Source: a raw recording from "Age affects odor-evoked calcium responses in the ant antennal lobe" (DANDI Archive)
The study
The authors image the antennal lobe of living clonal raider ants (Ooceraea biroi) during odour stimulation, to ask whether odour coding differs between young, nurse-like ants (about two weeks old) and older, forager-like ants (about two months old). Stimuli were five general odorants, two alarm pheromones or paraffin oil solvent.

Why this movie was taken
It is one trial of many, not chosen for what it shows. An 18-day-old worker was given 48% isopropanol (a general odorant), triggered from 2.4 to 7.4 s. GCaMP6s in Orco-positive olfactory sensory neurons reports calcium in their axons in the glomeruli. Two-photon imaging, right lobe; up is lateral, right is anterior. Top row: mean of 4 planes 25-70 µm deep; bottom: 4 planes 85-130 µm deep; other glomeruli are missed. Left: fluorescence, contrast set separately per row. Right: dF/F against the first 3 volumes (dark grey none, brighter a rise, black a fall). 40 volumes, 1.21 s apart, 0 to 47.18 s; 0.385 µm per pixel. Planes were aligned in x and y only: depth motion can give flicker or lobe-wide bright and dark mottling, and bleaching slow dimming. No clock or stimulus mark is visible in the two frames supplied.

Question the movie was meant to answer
Does calcium in the imaged parts of the antennal lobe change around the isopropanol stimulus and, if so, where, when and in which direction?

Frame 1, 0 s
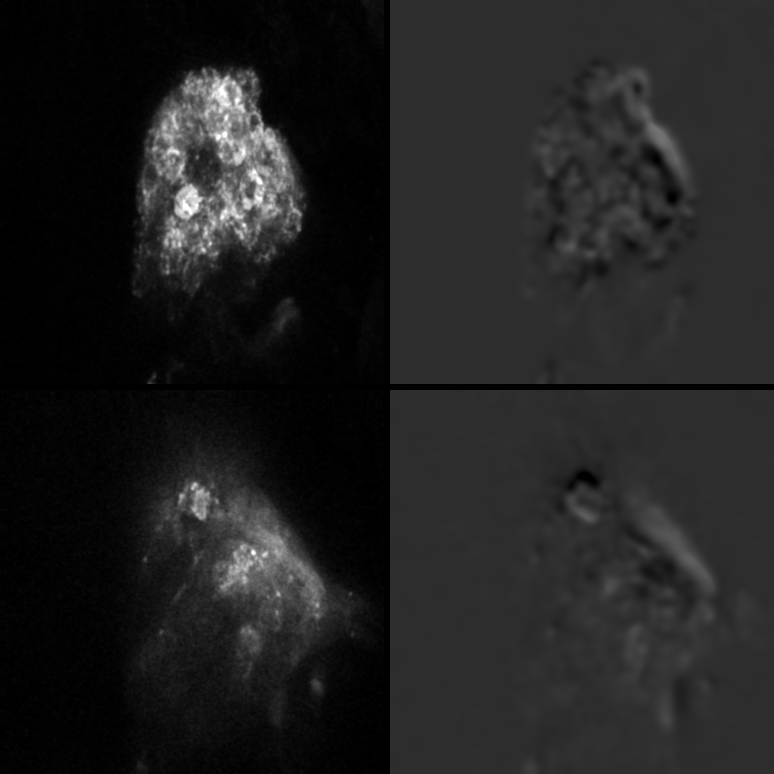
The Orco-positive olfactory sensory neurons are in their pre-odour state, with no convincing glomerular response. Their cell bodies lie in the antenna, and their axons run up the antennal nerve and end in glomeruli, the compact balls of neuropil packed through the shallow planes. Known from other work, neurons sharing an odorant receptor generally converge on one glomerulus, where they contact projection neurons and local interneurons, which are unlabelled here. Odour-evoked spikes open calcium channels in the axon terminals, so a GCaMP6s rise would report sensory input rather than lobe output. Isopropanol, due at 2.4 s, tests which glomeruli this young worker's neurons recruit.

Resting fluorescence is uneven: one shallow glomerulus stands out, and the deep planes hold only a few distinct clusters beside a diffuse anterior-lateral band, probably incoming axons. These differences could reflect axon density, indicator level or resting calcium, so brightness alone does not mean activity. In dF/F, the deep lateral glomerulus has a dark lateral edge against a brighter medial one, and the anterior margin pairs a bright strip with darker tissue inside. Such paired edges fit slight tissue movement better than calcium change, especially since this volume is itself part of the baseline.

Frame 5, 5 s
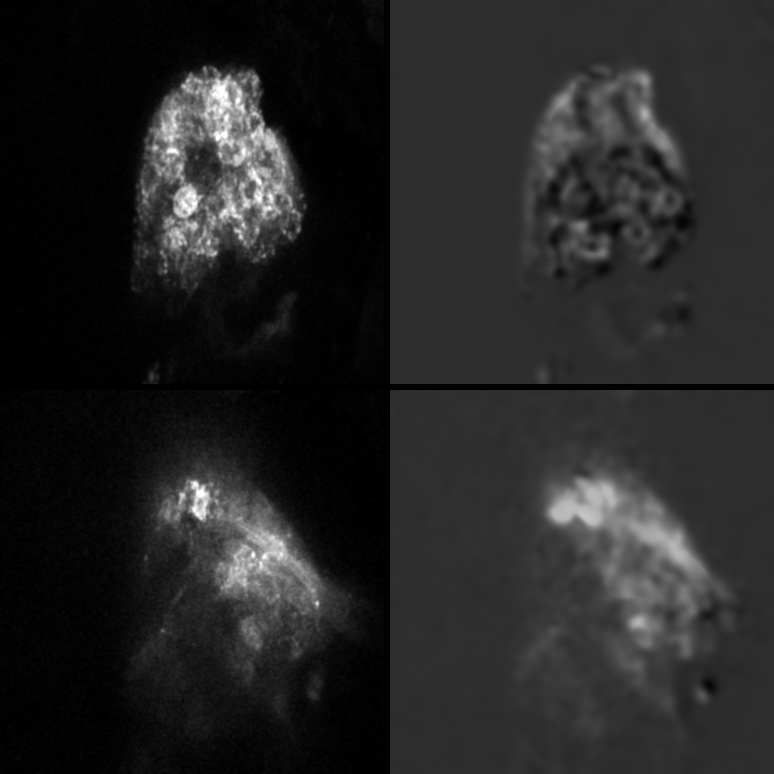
The sensory neurons are responding to isopropanol: calcium has risen in axon terminals across much of the imaged lobe, most strongly in a cluster at the lateral edge of the deep lobe. At 0 s the glomerulus there had paired dark and bright edges, which swapped sign around 2 s as movement would. Now it and its immediate neighbours brighten as solid patches by about 70%, with only a trace of dark edge, and the posterior one is also clearer in raw fluorescence. The deep lobe as a whole is up about 35%. Its fine structure hardly changes between 4 and 5 s, so new tissue entering the planes is a poor explanation. The rise is only hinted at near 4 s, within the earlier flicker; the lag after the trigger probably combines odour travel, spiking and GCaMP6s kinetics.

The anterior-lateral band and medial neuropil brighten by 30–40%, with spikes in incoming axons probably contributing. Shallow glomeruli are recruited more weakly: the lateral third gains about 20%, while the standout glomerulus does not change and the medial part stays mottled. Input thus looks widespread but graded, strongest laterally.

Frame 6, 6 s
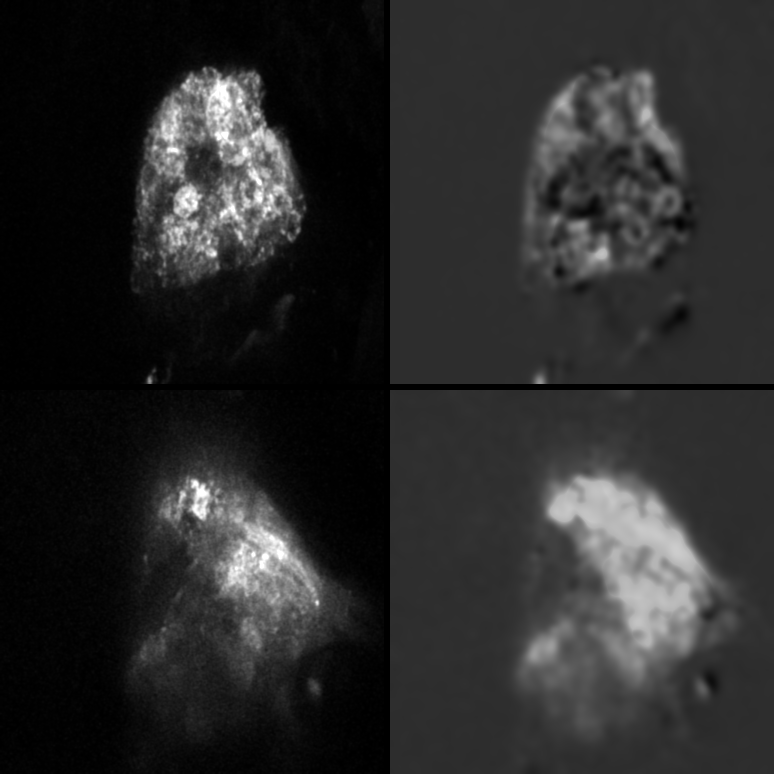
The sensory neurons recruit more axons while the odour is on. Within one volume the deep lobe goes from about 35% to 70% above its pre-odour level, as the rise spreads from the lateral cluster across the anterior-lateral band and into medial neuropil; a posterior-medial patch, faint at 5 s, nearly doubles its resting signal. The fine structure of the deep neuropil is as well preserved between 5 and 6 s as in quiet stretches, so most of this is probably calcium entering terminals already in view. Two other ants given the same odour show a similar deep spread at the same time.

Some depth shift accompanies it. In the shallow planes the medial notch fills in and the process beyond the anterior-medial edge fades, and different tissue entering the focal planes explains this better than calcium. The dark rounded area at the deep anterior-medial margin may simply be an unlabelled structure outlined by brighter neuropil.

Shallow recruitment also grows, to about 25% in the lateral glomeruli, whereas the standout glomerulus keeps its brightness, so its receptor type is probably insensitive to isopropanol. My earlier picture of lateral-weighted input widens: the lateral terminals led, and much of the lobe has followed.

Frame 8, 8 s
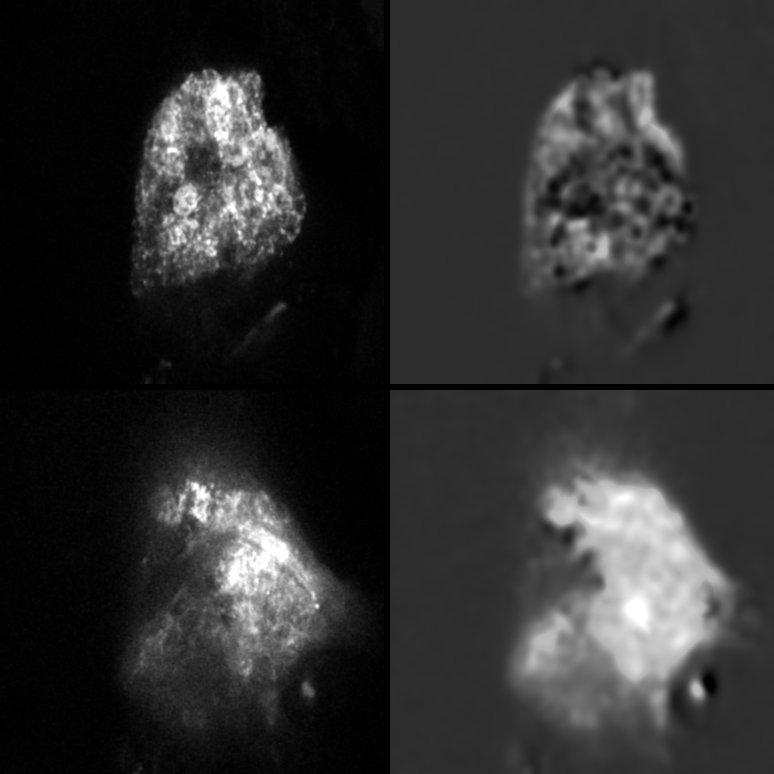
The sensory axons hold a strong odour response as the isopropanol pulse is due to end, and a brief movement adds to it at 8 s. By 7 s the deep lobe is about 90% above its pre-odour level with its structure unchanged from 6 s, which fits sustained calcium entry into axon terminals. Other isopropanol trials also keep climbing through the pulse.

At 8 s the deep anatomy is redrawn, so the jump to about 120% is not purely sensory. Grainy neuropil appears beside the lateral cluster, the deep lobe extends medially, and the isolated spot off its anterior-medial edge gains strongly paired bright and dark sides. The shallow process beyond the lobe becomes a straight strand. The new dF/F peak lies in medial neuropil that is only moderately bright, where a dim baseline would exaggerate any tissue shift.

The lateral terminals, first to rise, are already slightly below their 7 s level and acquire a dark medial fringe. The shallow planes keep their structure between 7 and 8 s, and their glomeruli remain up about 30% laterally and over 20% medially, so they too are probably recruited, though unevenly. Elsewhere no decay is visible about a second after scheduled offset, when GCaMP6s could still be bright.

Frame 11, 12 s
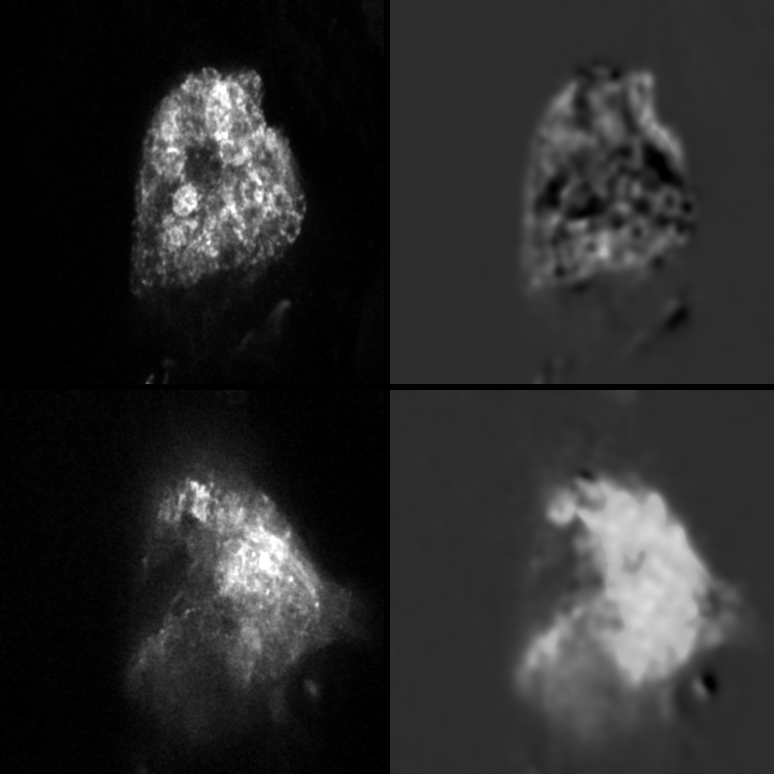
The deep sensory axons keep an elevated calcium signal more than four seconds after isopropanol should have ended, and this is probably still the odour response. The intense medial peak of 8 s is gone by 10 s, so movement did inflate that maximum. What remains is a broad plateau about 90% above the pre-odour level through the anterior-lateral band and medial neuropil, held from 10 to 12 s while the fine structure stays steady. The same odour gave plateaus outlasting the pulse in another trial of this ant and in two other ants, one of them with steadier tissue. Odour lingering in the airway or on the antenna, prolonged firing and slow calcium clearance could all hold it up; in flies, sensory axons can also stay active after odour offset (PMC5960692). A depth offset may still add to it.

The lateral terminals, first to respond, lose over a third of their rise from 8 to 12 s, so their calcium is probably falling earlier than in the central neuropil. Posterior-medially, the patch narrows to a strip.

Shallow glomeruli also begin to decline, from about 22% above baseline at 10 s to about 11% at 12 s. The standout glomerulus stays near its resting brightness, so it shows no late recruitment; the outlying process changes shape as movement continues.

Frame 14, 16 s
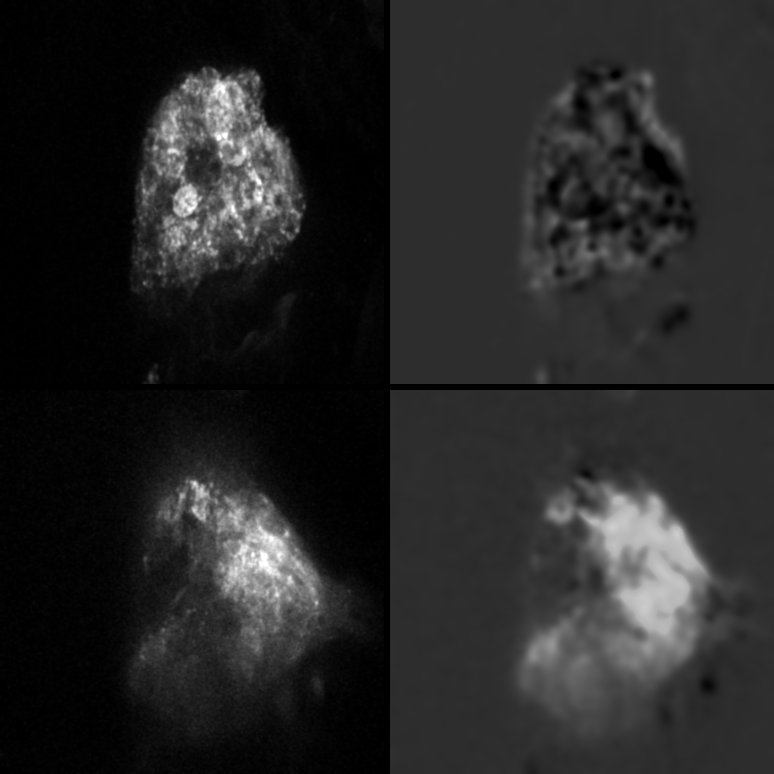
The deep axons are losing their raised calcium, more than eight seconds after isopropanol should have ended: the deep signal falls from about 90% above its pre-odour level at 12 s to about 55% at 16 s. Movement still interferes: the outlying shallow process switches between straight (12 and 15 s) and bent (13 and 16 s), and the deep plateau is wider when it is straight. Comparing like with like, the plateau still shrinks from 12 to 15 s and from 13 to 16 s, retreating from the medial neuropil toward the anterior-lateral band.

The lateral terminals fade from a solid patch to a faint ring, further along in their decline than the central neuropil. Their falling calcium fits this, though a changed depth could also hollow them. The remaining band outlasts a typical GCaMP6s decay, so lingering odour or prolonged firing probably contributes; deep axons of two other ants given this odour decline over a similarly long time. The posterior-medial strip dims more gradually.

Shallow glomeruli return to about their pre-odour brightness, losing the modest rise they gained during the odour. This is mostly recovery from excitation, with mottling from movement on top, rather than odour-evoked inhibition.

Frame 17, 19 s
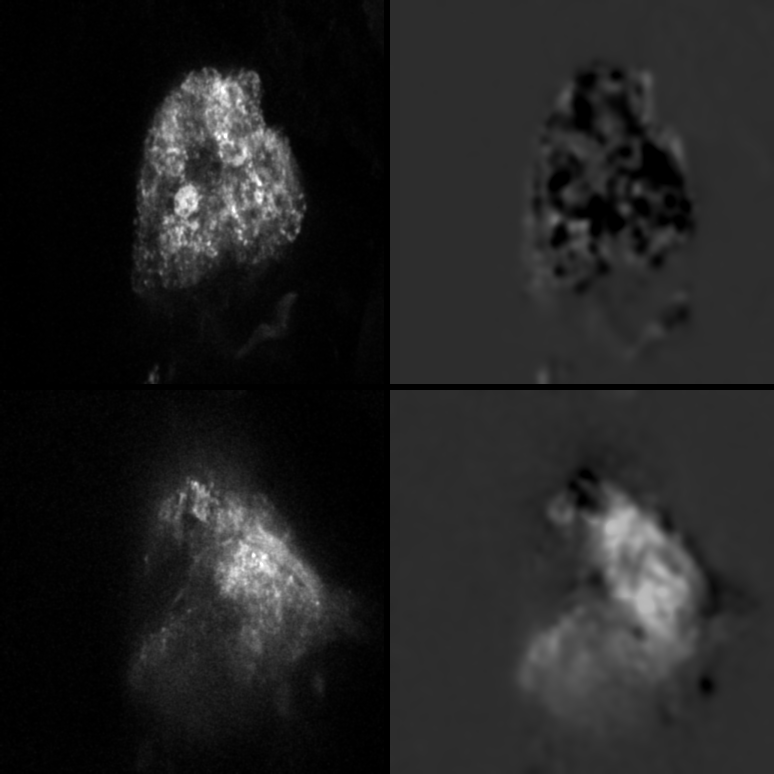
The deep axons go on clearing calcium, but a small shift of the lobe at 19 s makes part of the loss look sudden. The underlying decline is clearest in the posterior-medial neuropil, which falls from about 100% to 70% above its pre-odour level between 16 and 19 s, and in the lateral terminals, which drop to near baseline. The anterior-lateral band instead holds from 16 to 18 s and then loses most of its excess in one volume, faster than calcium removal after firing should run.

Other tissue changes at the same moment: a dark rim opens along the deep anterior-lateral border, the shallow medial notch deepens, and the outlying process bends and sharpens. The deep pattern nevertheless stays close to the one seen since 10 s, so a lasting return to the starting depth is not evident, and an offset held since then cannot by itself explain a signal that has fallen from about 90% to 27%. Calcium decay remains the better reading of the overall trend.

The lateral terminals remain a faint ring beside deepening dark tissue. Shallow brightness slips steadily to about 12% below baseline, with mottling that fluctuates; bleaching and drift fit this better than inhibition. The deep signal is still raised nearly 12 s after scheduled offset.

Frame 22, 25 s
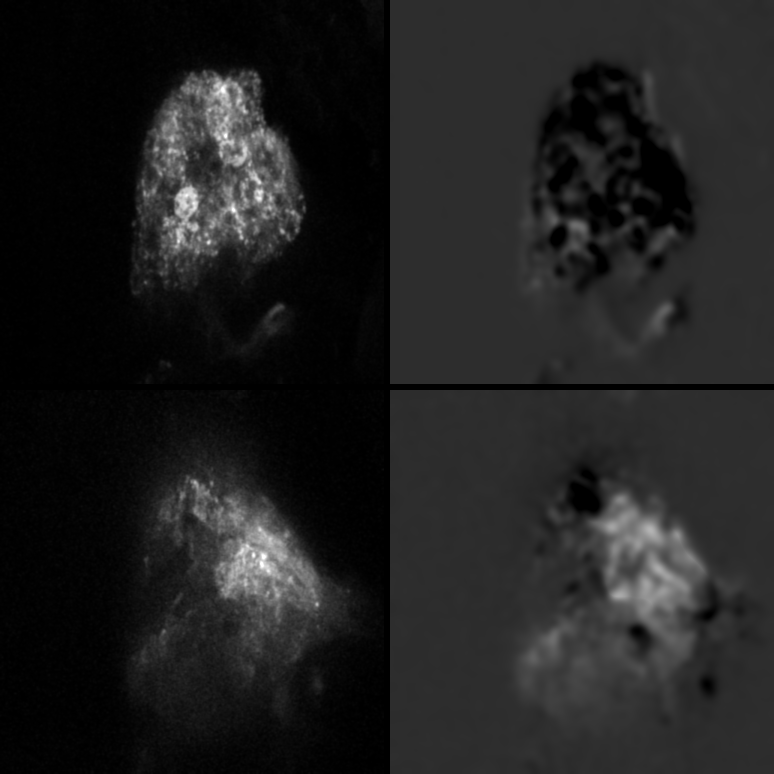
The deep sensory axons continue to lose calcium slowly, in tissue that sits somewhat differently from the baseline. The posterior-medial neuropil dims gradually from about 70% to under 50% above its pre-odour level between 19 and 25 s without a single-volume drop, which fits slow clearance or fading residual odour, though slow depth drift plus bleaching would add a similar trend.

The anterior-lateral band partly rebounds after 19 s, as its dark rim gives way to a bright edge, so that dip was indeed partly movement. It then declines slightly and breaks from a smooth plateau into streaks that largely keep their positions from 22 s onward; they probably outline axon bundles or displaced neuropil, not separately firing glomeruli. Averaged over the deep lobe, about 20% of excess signal remains nearly 18 s after scheduled offset. Another ant given the same odour keeps a larger excess at this time, so a slow tail of the response is plausible here, with displacement shaping its pattern.

The lateral ring has almost gone beside a solid dark patch, so no clear response remains there. Shallow darkening pauses at 21 s, then deepens while the outlying process straightens and bends again. A trial of this ant with ethylpyrazine shows comparable shallow dimming without the broad deep rise, favouring bleaching plus movement over inhibition.

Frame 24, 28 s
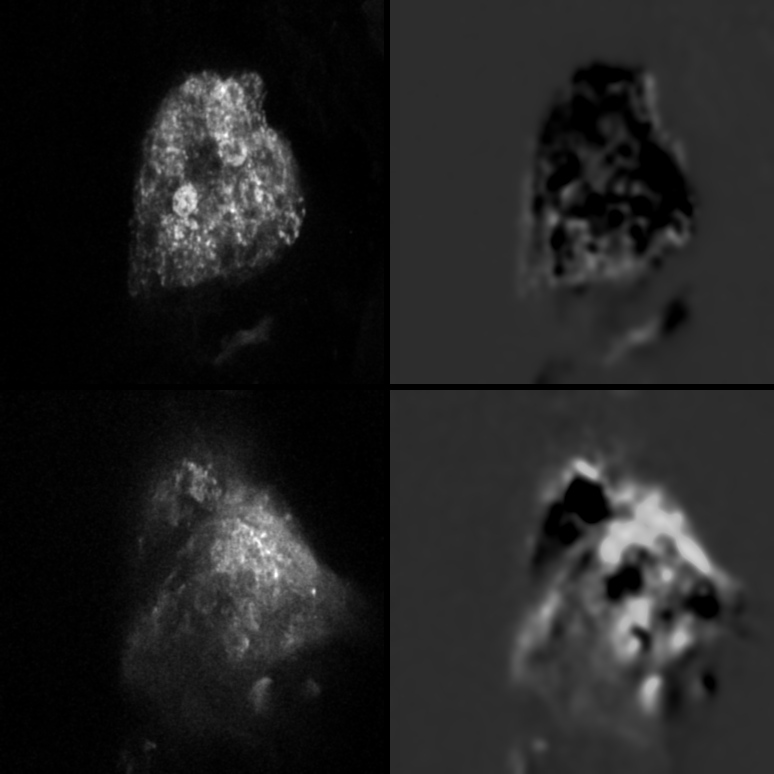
The antennal lobe probably jolts in depth at 28 s, so this abrupt deep signal is not a second sensory response. From 25 to 27 s the tissue barely changes: the anterior-lateral streaks and faint posterior-medial signal hold. Within the next volume the band merges into a saturated arc, while large dark patches open beside the lateral glomerulus and inside the neuropil.

Raw anatomy changes with it. Rounded, glomerulus-like outlines emerge in the deep medial neuropil, and a second compact body appears beside the isolated medial spot. The shallow medial notch fills in and the outlying process straightens. Calcium entry would brighten existing terminals, not bring new structures into view.

The filled notch, straight process and medial extension recall the 8 s volume, supporting a smaller movement behind that brief maximum. Yet this jolt, which redraws the deep lobe far more, lifts its average only from about 19% to 26% above baseline. Movement on this scale reshuffles bright and dark tissue and could not readily produce the near-doubling seen during the odour. The cause is unseen; muscle contraction or gut pumping is a guess. Shallow dark mottling persists, with no clear sensory inhibition.

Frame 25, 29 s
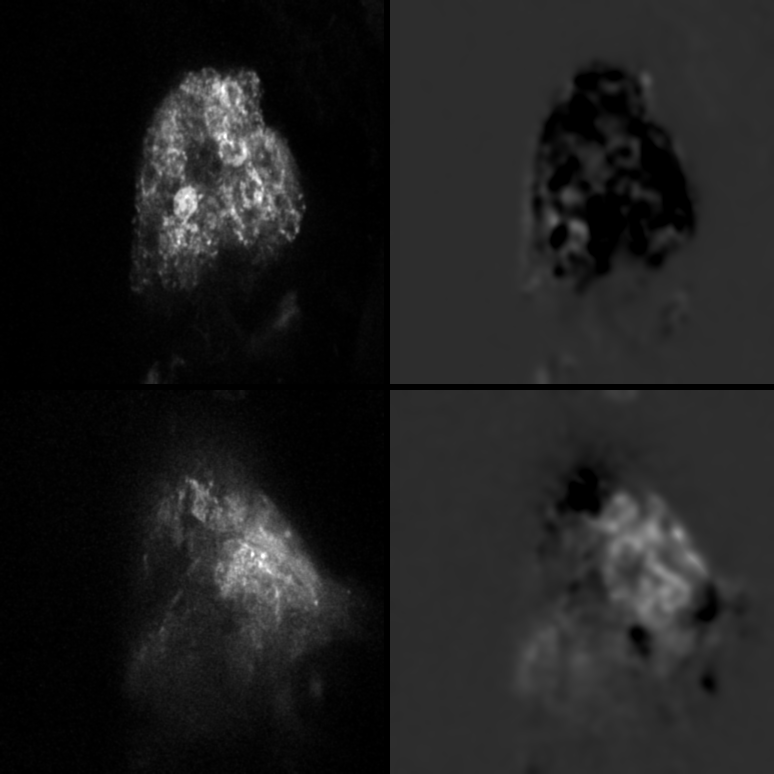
The antennal lobe springs most of the way back from its jolt, so the sudden loss of deep signal is not sensory axons clearing calcium. Within one volume the saturated anterior-lateral arc breaks back into moderate streaks, while the large dark patches beside the lateral glomerulus and inside the neuropil shrink or vanish. Falling calcium would not erase bright and dark areas together.

Anatomy reverses too: the rounded medial outlines and the brighter isolated body leave the deep planes, the shallow medial notch reopens and the outlying process becomes a short, bent piece. A small posterior-medial structure fades from the deep planes as one appears at a similar place in the shallow planes; if they are the same tissue, this is direct evidence of axial movement.

The surviving streaks and faint posterior-medial signal resemble those before the jolt but are weaker, the deep average having slipped from about 19% to 10% above baseline. This fits the fading tail of the odour response about 22 s after scheduled offset, mixed with bleaching and a slightly changed depth. The lateral terminals show no renewed response, and shallow darkening remains mottled, without clear inhibition.

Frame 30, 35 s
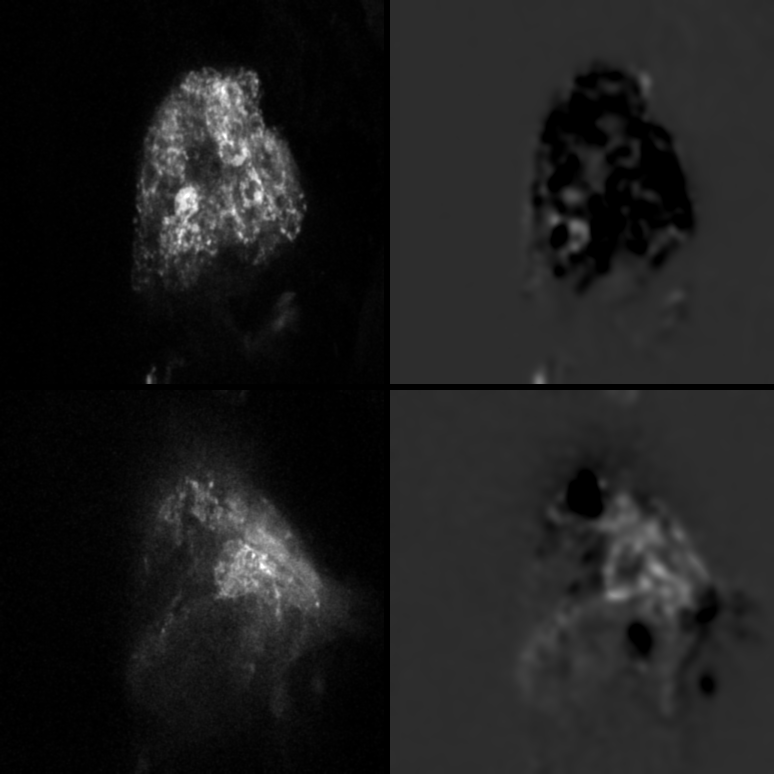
The odour response has essentially run out in the deep sensory axons: their average signal settles near its pre-odour level from about 30 s, more than 20 s after isopropanol should have ended, and no new response appears. If these axons have bleached, a little raised calcium could still be hidden. Around this level the lobe keeps shifting in depth. A dark rim along the deep anterior-lateral border appears at 30 s, vanishes at 31 s, broadens at 33–34 s and is gone by 35 s. Such reversals fit tissue crossing the focal planes, not calcium entering and leaving terminals.

The streaked band dims at 33 s, when the rim is broad. At 34 s a compact ring brightens in its anterior-medial part as the fine structure changes, and by the next volume it has been replaced by streaks and an outline around the central cluster, whose medial border also sharpens in raw fluorescence. A brief burst in one glomerulus is possible, but GCaMP6s would probably fade more gradually.

The dark patch at the lateral cluster becomes larger and more solid, probably because terminals bright at baseline have left the planes and bleached, though reduced resting calcium cannot be excluded. The faint posterior-medial arc is now only slightly above baseline, and shallow darkening remains mottled.

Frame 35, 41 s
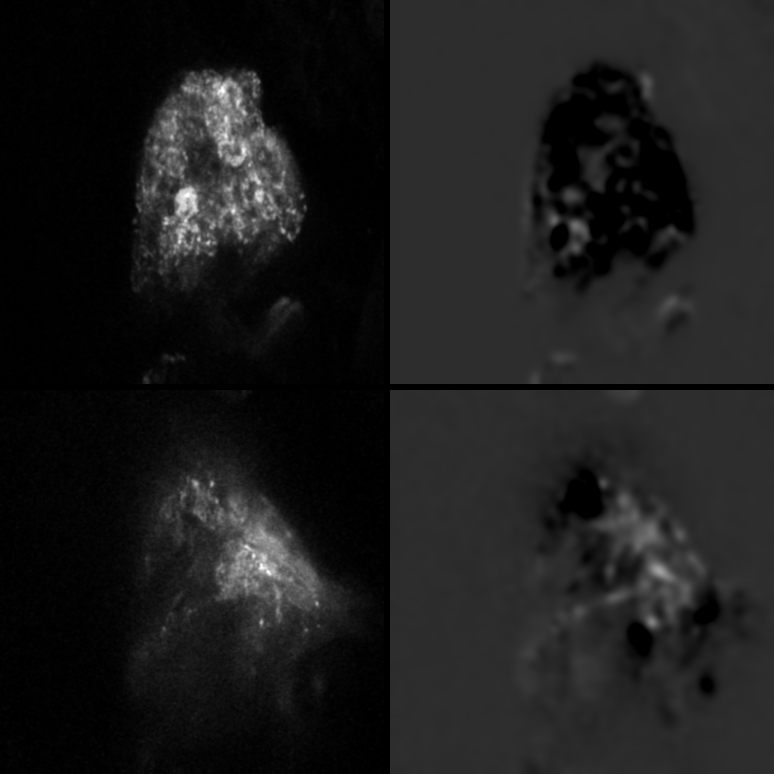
The antennal lobe keeps moving back and forth in depth, and the sensory axons show no sign of a new response more than 28 s after isopropanol should have ended. The outline around the deep central cluster and the posterior-medial arc both fade at 36 s, then return by 39 s in nearly the same form as at 35 s. Axons firing again could brighten terminals, but tissue revisiting the same focal plane better explains such a faithful repeat. At 40 s the dark anterior-lateral rim reopens while a shallow glomerulus shows a clearer ring, much as at 34 s; both changes largely reverse by 41 s as the outlying process bends.

The posterior-medial neuropil, which declined smoothly over the preceding half minute, now averages close to its pre-odour level. The thin arc that still comes and goes there follows depth, so it says little about lingering odour input. The lateral cluster stays dark throughout, fitting a lasting offset and bleaching, although reduced resting calcium remains possible. Shallow darkening stays mottled, with no clear inhibition.

